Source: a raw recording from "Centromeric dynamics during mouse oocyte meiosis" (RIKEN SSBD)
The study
A collection of confocal time-lapses of mouse oocytes in meiosis, on SUMO, PIAS ligases, Sgo2 and PP2A at centromeres, and on centromeric cohesion.

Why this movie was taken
It is one of several recordings of oocytes expressing dominant-negative PIAS tethered to kinetochores by a Rec8 fragment-CENP-C fusion. Here the construct is mNeonGreen-PIAS(dn)-Rec8f(nc)-CENP-C, in which the Rec8 fragment is, by its name, non-cleavable; companion movies use the cleavable form. Left panel: fluorescence, green for mNeonGreen on the fusion and magenta for H2B-mCherry (chromosomes), a maximum projection of 10 planes 2.6 µm apart, so depth is lost. Right panel: transmitted light, middle plane only. 147 frames, about 6.02 min apart, 0 to 879 min; 0.119 µm per pixel, 30 µm field. The meiotic stage at the first frame is not recorded. Whole-field jumps are probably the microscope re-centring. Images are smoothed, gamma 0.8, with one fixed contrast per channel, so a weak channel can show mostly background; bleaching is uncorrected. Two frames are missing and black. The recording was not chosen for what it shows.

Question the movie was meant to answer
How do the chromosomes and the tethered fusion behave over time in an oocyte carrying the non-cleavable form? (Inferred from the record.)

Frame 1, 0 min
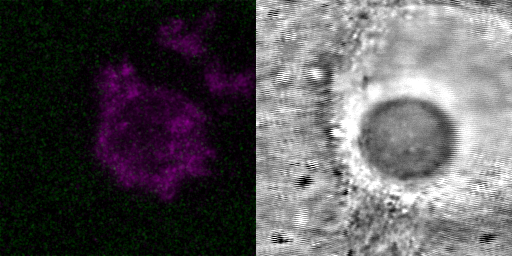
This mouse oocyte is still in prophase I, with its germinal vesicle intact. In transmitted light, one large round nucleolus, about 11 µm across, sits inside smooth nucleoplasm bordered by granular cytoplasm. H2B-mCherry shows chromatin wrapped around the nucleolus as an uneven shell, with a few separate clumps elsewhere in the nucleus. This resembles the surrounded-nucleolus arrangement typical of fully grown oocytes, and no individual bivalents have condensed yet.

When the oocyte resumes meiosis, CDK1 activity normally breaks down the envelope, the nucleolus disassembles and chromosomes condense into bivalents, which a spindle aligns over several hours. At anaphase I, separase cleaves Rec8 cohesin along the arms so homologs part, while Sgo2-PP2A keeps centromeric Rec8 dephosphorylated and intact, holding sister chromatids together until meiosis II.

The fusion is designed to use CENP-C to place dominant-negative PIAS, probably interfering with local SUMO ligation, at centromeres and kinetochores. Its Rec8 linker should resist separase, so the tether should persist through anaphase, whereas a cleavable linker could release it. The mNeonGreen signal is only diffuse noise now, without centromeric foci, so the fusion is below detection, perhaps because it has not yet accumulated; its loading cannot be judged.

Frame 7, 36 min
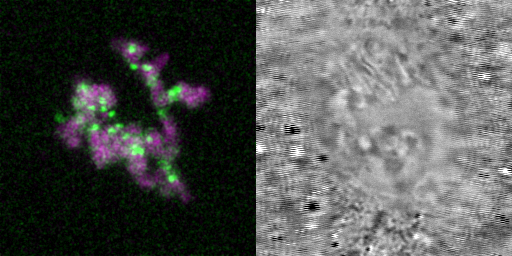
The oocyte has resumed meiosis and gone through germinal vesicle breakdown. The nucleolus is still sharply outlined at 6 min, has shrunk to a small remnant by 12 min, and is gone by 18 min along with the distinct nuclear border. This fast collapse fits rising CDK1 activity. H2B chromatin meanwhile draws in from its perinucleolar shell and condenses into thicker, brighter clumps, though most bivalents cannot yet be told apart.

The fusion appears as faint foci on the chromatin at 18 min, is bright by 24 min, and resolves into many compact spots by 36 min, as expected for CENP-C-directed centromere loading. Loading this soon after breakdown suggests that a dilute cytoplasmic pool, previously undetectable, gained access to the chromosomes, so shortage of protein is a less likely reason for its earlier absence; CDK1-dependent binding could also contribute. Many foci lie along the inner edges of the clumps, perhaps reflecting former perinucleolar clustering or early microtubule pulling.

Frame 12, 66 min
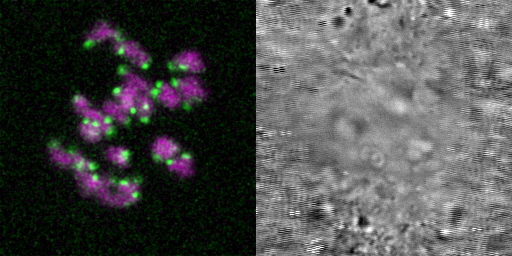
The oocyte is in early prometaphase I, and its tangled chromatin is resolving into individual bivalents. At 42 min the H2B-marked chromosomes are still joined in a branched mass, with a fusion-rich bridge linking one outlying bivalent to its neighbours. By 48 min that bridge has parted, and by 60 min many short, compact bodies stand apart, some with foci toward opposite ends, as expected for the centromeres of paired homologs. Condensin-driven compaction and topoisomerase II decatenation probably free them, with early microtubule forces helping to spread them.

The fusion stays concentrated in bright centromeric foci, but these become more separate and no longer mostly face inward. This favours former clustering around the nucleolus as the source of the earlier pattern, and probably reflects shared pericentromeric clusters coming apart.

Although the nuclear border was lost by 18 min, a clear zone around the chromosomes has a sharp curved outline again at 42–48 min, then blends with the cytoplasm by 54–60 min. It probably marks microtubules growing around the chromosomes and pushing organelles or membrane remnants to their edge. Bivalents remain scattered without a metaphase plate, so stable bipolar alignment is not yet evident, and the tether's resistance to separase remains untested.

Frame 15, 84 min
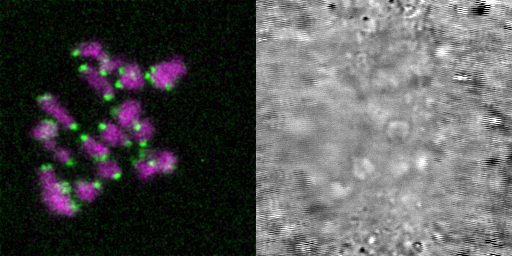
The oocyte remains in prometaphase I, and its bivalents are now separating and probably coming under opposing pulls. By 72 min the crowded central chromatin has loosened, and a rod-shaped bivalent about 5 µm long stands free with fusion foci at both ends. By 84 min several others show the same form, as expected for paired homologs whose near-terminal mouse centromeres face opposite ways while chiasmata and arm cohesion hold them together.

Several of these rods lie roughly parallel by 78–84 min, which suggests that microtubules are beginning to share an axis. However, neither spindle nor attachments are labelled, and projection could exaggerate the order. An outlying pair draws closer to the central bivalents by 84 min, so movement is not simply outward spreading. Other bivalents still touch in a lower group, and no metaphase plate has formed. The fusion remains in discrete centromeric foci, so its presence has not visibly prevented bivalent individualization.

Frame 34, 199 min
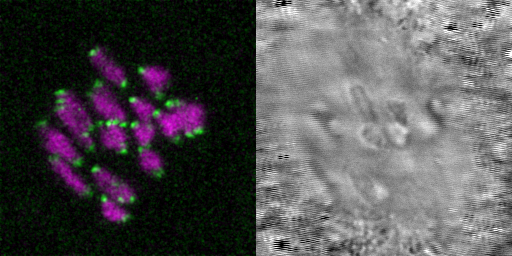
The oocyte has moved through prometaphase I, organizing its bivalents along a shared axis without yet forming a tight metaphase plate. At 102 min the bivalents lie along a curved band around a chromosome-poor centre, resembling the prometaphase belt described in other mouse oocytes, though flattening of depth prevents certainty. By 120–144 min most are parallel rods with fusion-marked centromeres toward opposite ends, and this order persists to 199 min. Such lasting alignment strengthens the earlier inference of a bipolar spindle and suggests that opposing kinetochore pulls are being resisted by chiasmata and arm cohesion.

Congression is slower and less stable than orientation. Outlying bivalents at 144 and 163 min give way to a more compact group at 181 min, but by 199 min one again projects along the axis and the rest remain staggered. Ongoing attachment correction could explain this. The smooth, granule-poor zone around the chromosomes fits a spindle excluding organelles. The tethered fusion remains centromeric and has not prevented apparent bi-orientation; without a control, any delay cannot be attributed to it.

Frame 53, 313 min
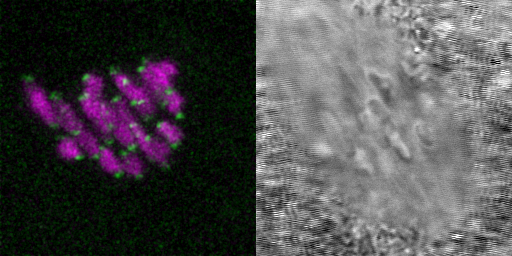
The oocyte remains in prometaphase I, with its bivalents holding a common orientation but still exchanging positions along the spindle axis. They gather into a shorter band by 253 min, then are staggered again at 277 and 295 min and overlap in several tiers at 313 min. This argues against steady progress toward a plate; kinetochores probably keep correcting attachments while chromosome-arm and kinetochore forces remain unbalanced.

Fine streaks parallel to the bivalents, clearest in transmitted light at 277 min, strengthen the case for a bipolar spindle. Some bivalents are slender, with fusion foci near their ends, suggesting tension, and none visibly splits into homologs, so arm cohesion appears to hold. About five hours after breakdown, the lack of anaphase is not itself abnormal for mouse oocytes.

The fusion stays centromeric, but many foci look dimmer by 313 min; bleaching could explain this as well as protein loss. The non-cleavable linker remains untested.

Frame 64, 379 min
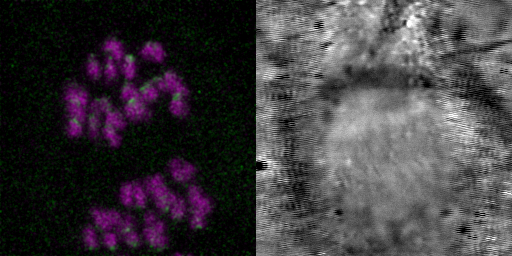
The oocyte has entered anaphase I, and its homologs have separated in 12 min or less. At 367 min the chromosomes form a flat disc of about 20 discrete bodies, matching the mouse's 20 bivalents, with fusion foci over their middles. This is a plate seen down the spindle axis, both homologs overlapping in projection, so the complex has probably turned. The staggered tiers I read earlier as poor congression may thus partly have been a tilted plate.

By 379 min two chromosome sets lie roughly 13 µm apart, with no chromatin visibly bridging them. This implies APC/C activation and separase cleavage of arm Rec8 about six hours after breakdown, so the kinetochore-tethered PIAS(dn) did not block homolog separation.

The fusion remains on chromosomes of both sets, though fainter and more diffuse. Retained signal fits a non-cleavable linker, but bleaching or changed depth could explain the dimming. Crowding, and a field edge cutting through one set, prevent judging segregation accuracy or sister cohesion.

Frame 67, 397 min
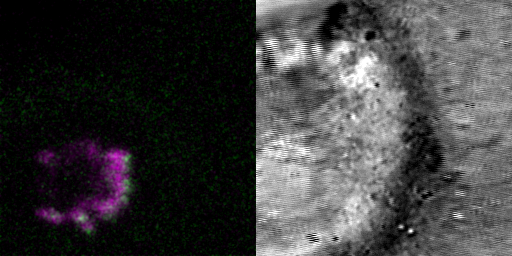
The oocyte is moving from anaphase I toward telophase, and its separated chromosomes are closing up into a compact group. At 385 min the one set in view, partly cut off by the field edge, still shows many discrete bodies with fusion foci. By 397 min its H2B-marked chromosomes have merged into a hollow, ring-like mass about 11 µm across. Probably they are shortening and packing together as CDK1 activity falls, with central-spindle microtubules perhaps filling the gap.

Fusion foci concentrate along one outer rim, as expected if centromeres lead toward a pole. They are clearer than at 379 min, so the fading I noted then was probably at least partly loss of depth or focus. Their persistence after homolog separation fits a separase-resistant tether, though CENP-C could retain a fragment and no cleavable comparison is shown.

A curved border in transmitted light at 391 min may be cortex or a forming polar body, but the partner set is out of view, so cytokinesis and the fate of this set remain unresolved.

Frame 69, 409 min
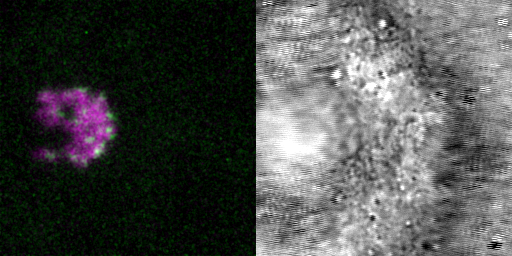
The visible set of separated chromosomes keeps packing together, with anaphase I probably giving way to telophase I. The H2B-marked mass shrinks from about 11 to 9.5 µm across, and its open ring partly fills by 409 min, though a gap remains on one side. Chromosomes are probably drawing together as the spindle reorganizes, although rotation could also change the outline. They stay condensed, as expected in mouse oocytes, which normally enter meiosis II without rebuilding a nucleus.

Fusion foci are sharp again and lie around the outer arc and inside the mass, including beside the central hole. This weakens my pole-leading reading at 397 min: the one-sided rim may have come from viewing angle. Discrete foci about 30 min after homologs parted argue against wholesale loss of the tether, but do not show that its linker is intact.

The partner set remains out of view, and no cleavage furrow is identifiable, so polar-body extrusion is still unresolved.

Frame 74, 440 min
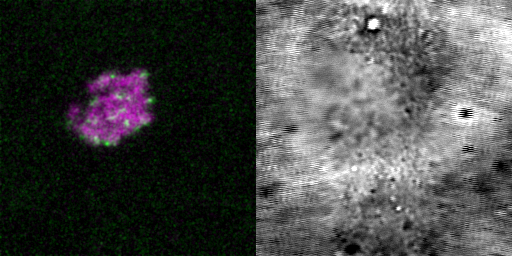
The oocyte is probably passing from telophase I toward meiosis II, with its visible chromosome set closing its gap without decondensing. The H2B mass is an open crescent at 415 min, its gap narrows to a notch by 421–427 min, and it becomes an almost solid, irregular cluster by 433–440 min. It stays about 9–11 µm across, so the overall shrinkage noted earlier has largely stopped. Central-spindle microtubules may be giving way to a new meiosis II spindle, but rotation in projection could also hide the gap. A smooth, granule-poor zone around the chromosomes fits continued organelle exclusion by microtubules.

Many fusion foci line the crescent's convex edge at 415–421 min, partly reviving the idea that centromeres led toward a pole. By 433–440 min they are sharp throughout the cluster too, suggesting that this order is loosening or the set is turning. The fusion thus persists about an hour after homologs parted, although sister pairs cannot be resolved.

Transmitted light shows a blurred curved outline, roughly 25 µm across, around this region from 421 min. It could be a first polar body lying above or below the plane, but the partner set remains out of view.

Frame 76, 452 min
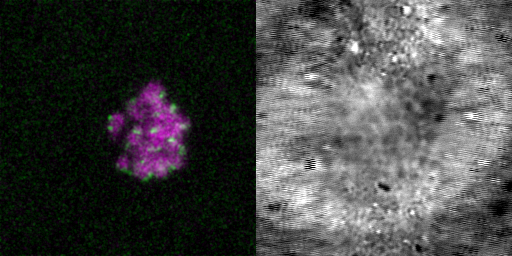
The oocyte has probably begun prometaphase II, with its packed chromosomes starting to loosen and become separate again. The solid H2B cluster at 440 min opens a cleft on one side by 446 min. By 452 min it has spread from about 10 to nearly 12 µm along its longer axis, and one small body stands apart from the rest. This suggests that a forming meiosis II spindle is beginning to pull on individual chromosomes, though rotation in projection could also expose the gap.

The separate body carries two fusion foci about 1.2 µm apart on its outward side. It is probably one dyad, with resolved sister centromeres on a shared chromosome, as expected if centromeric cohesion survived anaphase I; two overlapping chromosomes remain possible. The outward centromeres would fit kinetochore-led movement, but no microtubules are labelled.

Fusion foci are crisp across the group, so centromeric retention continues over an hour after homologs parted, without proving the linker is intact.

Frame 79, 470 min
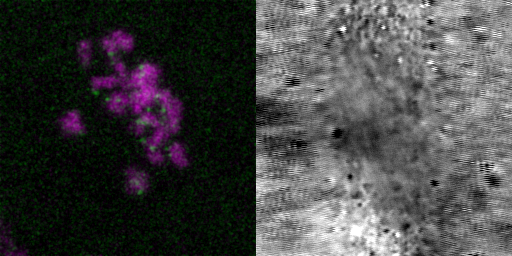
The oocyte is in what is probably prometaphase II, and its chromosomes are scattering rather than settling onto a plate. The H2B-marked group lengthens from about 12 to 18 µm between 452 and 470 min, opening gaps between individual chromosomes too wide for rotation alone to explain easily. Unequal microtubule pulls in a young meiosis II spindle could do this, since attachments are still being made and corrected. Premature loss of centromeric cohesion would also scatter chromosomes, but these bodies cannot be reliably sorted into dyads or single chromatids, or counted.

The body that had detached by 452 min is now about 4 µm from its neighbours, but its fusion foci no longer stay on its outward side, so kinetochore-led movement is less well supported. Foci elsewhere are fainter and missing from several chromosomes. H2B dims by a similar proportion over the same minutes, so less overlap or a shift in depth explains at least part of this without loss of fusion. A new patch of H2B at the field edge could be the partner set in a polar body, or another stray chromosome.

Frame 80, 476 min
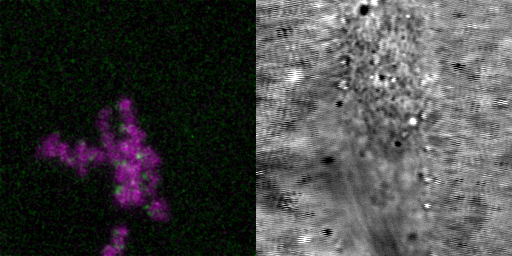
The chromosomes are still rearranging in what is probably prometaphase II, drawing partly back together without forming a plate. The H2B-marked main group shortens from about 18 to 14 µm, but a chain of chromosomes now reaches about 8 µm out to one side, and a small separate pair of bodies lies beyond the other end. The isolated chromosome seen earlier at that flank may have joined the chain, although the field has shifted and projection prevents firm tracking.

Faint parallel streaks now run through the smooth, granule-poor cytoplasm close to the main group. They support a microtubule array, probably a forming meiosis II spindle. The side chain could reflect unequal pulls or a poorly focused spindle, and detached chromatids remain possible.

Fusion foci remain across much of the main group but are no brighter than at 470 min, so the recent dimming has not reversed; they are sparse on the side chain. Depth, bleaching and gradual loss all remain possible. The edge patch is no longer identifiable, so the partner set remains unresolved.

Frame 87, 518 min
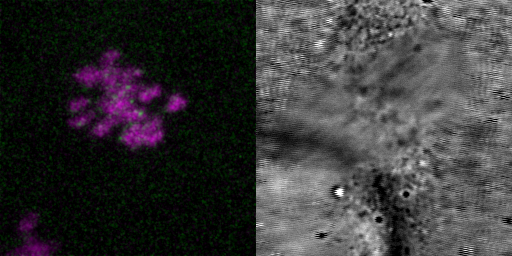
The oocyte remains in what is probably prometaphase II, with its chromosomes scattering further and then regrouping without forming a plate. Between 482 and 494 min single bodies lie up to about 10 µm from the main H2B mass; by 512–518 min most are back in a loose group about 13 µm across. Their return suggests that microtubules still capture and move them, although turning in projection may contribute. Streaks across the granule-poor zone now run obliquely past the chromosomes, so the probable spindle has turned or reorganized. Some strays at 506 min look smaller than their neighbours and could be single chromatids, but dyads seen end-on are equally plausible.

From 482–488 min a curved border emerges, enclosing a smooth, rounded territory. Dim H2B lies on its far side at 482, 494 and 506 min and is largest at 518 min. This is probably the partner set in the first polar body, supporting completed cytokinesis.

Fusion foci persist mainly within the main group but are faint or missing on many outer chromosomes; bleaching, depth and real loss cannot be distinguished.

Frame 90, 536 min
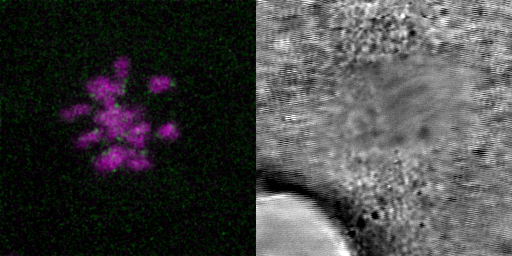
The oocyte remains in what is probably prometaphase II, still without a plate. The H2B-marked group stays about 13–14 µm across, but its chromosomes keep changing places. One small body lies about 5 µm from the group on the polar-body side at 524 min; it is gone by 530 min, when several larger bodies stand off the group, and by 536 min no chromosome is that far out. The strays may be recaptured by microtubules, but tracking across 6 min is uncertain. The body at 524 min covers only about 2.3 µm², less than half the 5–6 µm² of those at 530 min, so it could be a single chromatid, though the smallest mouse dyad or one seen end-on could look alike.

Oblique streaks strengthen within a smooth, granule-poor oval by 536 min, supporting a persisting spindle. The chromosomes lie toward one side of this oval, extending beyond it, so they seem poorly gathered at its midzone, though projection may exaggerate this.

The oocyte border sharpens against a smooth space, and the probable polar-body chromatin leaves view by 536 min. Fusion foci are faint but remain on several outer chromosomes, arguing against complete loss there.

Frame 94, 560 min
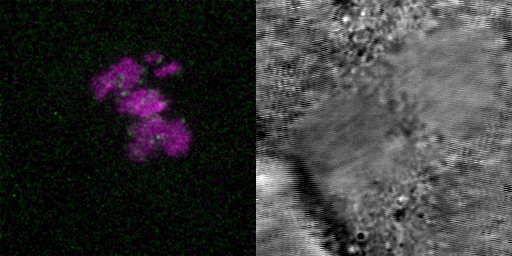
The oocyte is probably moving from prometaphase II toward metaphase II, with most chromosomes congressing into a band. The H2B-marked group is broad and irregular at 536–542 min, draws into an oblique band by 548–554 min, and by 560 min forms three tight clumps in a row about 13 µm long and 4–5 µm wide.

This band lies across the fine streaks, with smooth, granule-poor cytoplasm on both sides, as expected for a plate at a bipolar spindle's midzone. My earlier impression that chromosomes sat to one side of the spindle may thus have come partly from seeing it tilted. One spindle half now reaches toward the nearby cortex.

Congression is incomplete. One body projecting toward the cortex at 554 min is no longer separate at 560 min, but two small bodies then lie off the plate on the inward side. They could be uncongressed dyads or single chromatids. Sparse fusion foci remain on the chromosomes, so some tether persists, and no anaphase II separation is visible.

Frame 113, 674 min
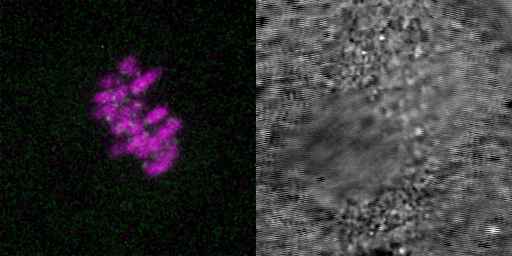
The oocyte holds a metaphase II-like arrangement for almost two hours, with a fairly steady plate but chromosomes that keep leaving it. The chromosomes stay in a band about 12–13 µm long between two smooth, streaked half-spindles, so bipolarity persists. The band is narrowest, about 7–8.5 µm along the spindle axis, from 620 to 668 min, and about 9 µm by 674 min. From 614 min many chromosomes are elongated along that axis, suggesting opposing pulls, yet they remain staggered.

Strays show that alignment is still being lost and regained. One body lies on the inward side at 578 min and is no longer separate at 596 min. By 626 min one stands off the opposite, polar-body side, joined by a second farther out at 638 min; one is still 4–5 µm out at 656 min. At 668 min bodies lie off both sides, and none clearly stands apart at 674 min. Recapture and attachment correction could explain this. Single chromatids that cannot bi-orient are a plausible alternative, but sister pairs remain unresolved.

No two-set separation is visible, as expected under the Emi2-dependent metaphase II arrest (PMC1794241). Fusion foci are faint but have dimmed no further since about 500 min, so the earlier loss of signal has levelled off.

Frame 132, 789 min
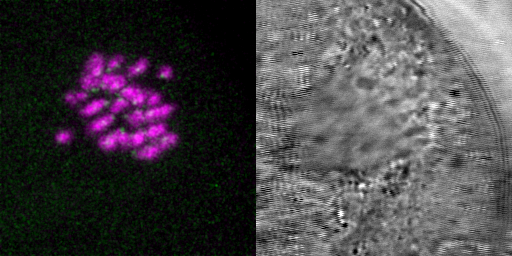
The oocyte still appears arrested in a metaphase II-like state, but its plate is loosening along the spindle axis. The H2B-marked band, about 9 µm deep at 674 min, becomes several tiers of parallel rods by 735–753 min and reaches about 11–12 µm by 777–789 min, while its length stays near 13–14 µm. The rods' shared direction and persistent streaks suggest that microtubules still orient them, though spindle tilt may contribute to the broadening. A cell edge now lies beyond the half-spindle that pointed inward at 560 min, so the spindle or oocyte has probably moved or turned; this is the cortical side here.

Two bodies lie on the side away from that edge at 692 min and none stands clearly apart by 735 min; at 789 min small isolated bodies flank the array on opposite sides. Each carries roughly one-fortieth of the total H2B signal, about one sister chromatid's share. Single chromatids are therefore a serious possibility, and would imply weakened sister cohesion, though the smallest dyad could be almost as faint. Without two separated sets, this is not recognizable anaphase II.

Smooth cytoplasm persists inward, while the cortical side looks more granular by 789 min, so that half-spindle may have shrunk or left the transmitted-light plane. Faint fusion foci remain on many chromosomes, so some tether endures nearly seven hours after homolog separation.

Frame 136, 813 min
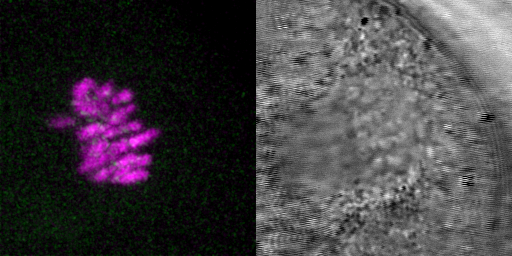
The oocyte remains in a metaphase II-like state, and its plate is partly regathering after the loosening seen by 789 min. The array, still open at 795–801 min, narrows from about 12 to 11 µm along the spindle axis between 807 and 813 min. Both flanking strays draw closer to it by 807 min and no longer stand apart at 813 min, while a dim rod persists on the inward side. Microtubules are probably bringing chromosomes back, although the changing H2B brightness suggests some rotation or depth shift as well.

At 801 min the cortical-side stray carries a clear fusion focus facing the plate, with its arm trailing outward, as expected for kinetochore-led congression. It, the opposite stray and the dim rod each hold only about one-fortieth of the H2B signal. Three such small bodies at once fit single chromatids better than dyads, although sampling in depth could lower their signal and sister pairs are not resolved directly.

Smooth, streaked cytoplasm is again visible toward the cortex at 807 min, so the half-spindle I suggested might have shrunk was more likely out of plane. No anaphase II separation is visible. Fusion foci, crisp at 795–801 min, are about a quarter dimmer by 813 min.

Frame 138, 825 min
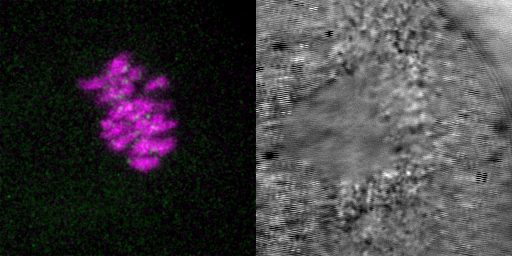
The oocyte is still holding its metaphase II-like state, and its array continues to gather a little without forming a tight plate. The H2B-marked array narrows from about 11 to 9.5 µm along the spindle axis by 819–825 min, while its length across the axis stays near 13.5 µm. A small group at one end becomes partly set off from the main array. Uneven microtubule pulls could do this, although the softer outlines at 825 min suggest some tilt or depth change.

One short rod on the cortical side separates from its neighbours by 819 min and stays apart, while the inward rod brightens and its base meets the chromosomes by 825 min. Alignment is thus being lost and regained together, and sister pairs remain unresolved.

Streaked cytoplasm persists inward. The cortical half-spindle zone, smooth at 819 min, is granular again at 825 min, which favours spindle tilt over shrinkage. Faint fusion foci remain among the rods, so some tether persists, and no anaphase II separation is visible.

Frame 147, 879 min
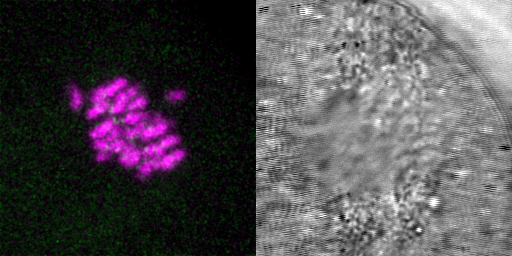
The oocyte ends the recording still in a metaphase II-like state, after another round of loosening and partial regathering. The H2B-marked chromosomes spread into distinct parallel rods by 855–861 min, across about 11–12 µm along the spindle axis, then tighten to about 9.5 µm by 873–879 min, though tilt may contribute.

Faint fusion foci at 855–861 min lie mostly in the gaps between inward and cortical rods. This suggests centromeres near the equator with arms extending outward on both sides. Some tiers I read as poor alignment may therefore be sister arms of bi-oriented dyads, although their pairing is unresolved.

Alignment is nevertheless incomplete: one small body leaves the inward side by 861–867 min, and another stands off the cortical side at 873–879 min. The cortical one again holds only about one-fortieth of the H2B signal or less, so it may be a single chromatid; the inward one is larger. Unstable attachment of small dyads remains possible.

Streaked cytoplasm supports a persistent spindle without recognizable anaphase II. Some tether survives about eight hours after homolog separation, but without the cleavable comparison this cannot be credited to the linker.

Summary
In this oocyte, microtubules act on kinetochores, and normally cohesin holds homologs together until separase cuts arm Rec8 and sisters until meiosis II. The nuclear border and nucleolus disappeared between 6 and 18 min, and the PIAS(dn) fusion appeared as foci on condensing chromatin from 18 min. Bivalents separated from one another by 84 min, and by 120–144 min most lay along a shared axis, implying a bipolar spindle, though they stayed staggered. Homologs parted between 367 and 379 min, so arm cohesion was probably released. One set compacted without decondensing until 440 min, and a probable first polar body, with dim chromatin beyond its border, came into view from 482 min. The chromosomes loosened from 446 min, scattered and regrouped, then formed a band across a streaked spindle by 560 min. This metaphase II-like plate was narrowest at 620–668 min, then loosened and partly regathered, with repeated strays, to 879 min. No anaphase II was recognizable, as expected under Emi2-dependent arrest (PMC1794241).

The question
Partly answered. Chromosomes completed homolog separation despite the fusion (367–379 min), then aligned only incompletely in meiosis II (446–879 min). The fusion marked centromeres from 18 min, at opposite ends of bivalents in meiosis I (84, 313 min). Clear foci remained after homologs parted (409–452 min), and faint ones at 855–861 min, so some tether survived anaphase I. This fits a non-cleavable linker but does not prove it: in companion oocytes carrying the cleavable form, weaker foci also remain after homologs part, and fading through meiosis I is similar. CENP-C could retain a fragment in either case. Two of three cleavable oocytes examined also had straying chromosomes in meiosis II, while one held about 20 bodies in an ordered plate. Sister cohesion, segregation accuracy and any effect of PIAS(dn) or of the linker therefore cannot be settled from this oocyte.

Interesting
1. Small bodies repeatedly left the meiosis II group (482–506, 626–668, 789–801, 873–879 min). At 801 min three separate bodies each held only about one-fortieth of the H2B signal, one sister chromatid's share; the ordered companion plate usually had one body that small. Weakened centromeric cohesion is thus a reasonable suspicion, with moderate confidence, though small dyads and depth sampling could mislead. Chromosome spreads with centromere staining, plus Sgo2 and Rec8 labelling against a catalytically active or untethered PIAS control, would test this.

2. The fusion went from undetectable at 0 min to bright foci by 24 min, just after nuclear breakdown, and companion oocytes with either linker show the same rise. Nuclear exclusion of a cytoplasmic pool is plausible; cell-cycle-dependent binding is an alternative. I am moderately sure that loading is linked to breakdown. Holding oocytes in prophase with milrinone, with and without a nuclear localization signal on the fusion, would test this.

3. Fusion foci lost about half their brightness during meiosis I while H2B stayed level, fell again by 500 min, then changed little to 879 min although H2B brightened. Both linker forms fade similarly in meiosis I, so cleavage does not explain that part. Bleaching or centromeric turnover could; bleaching alone fits the late plateau less well unless new fusion keeps loading. Varying light dose, and tagging both ends of the fusion, would separate bleaching from cleavage.

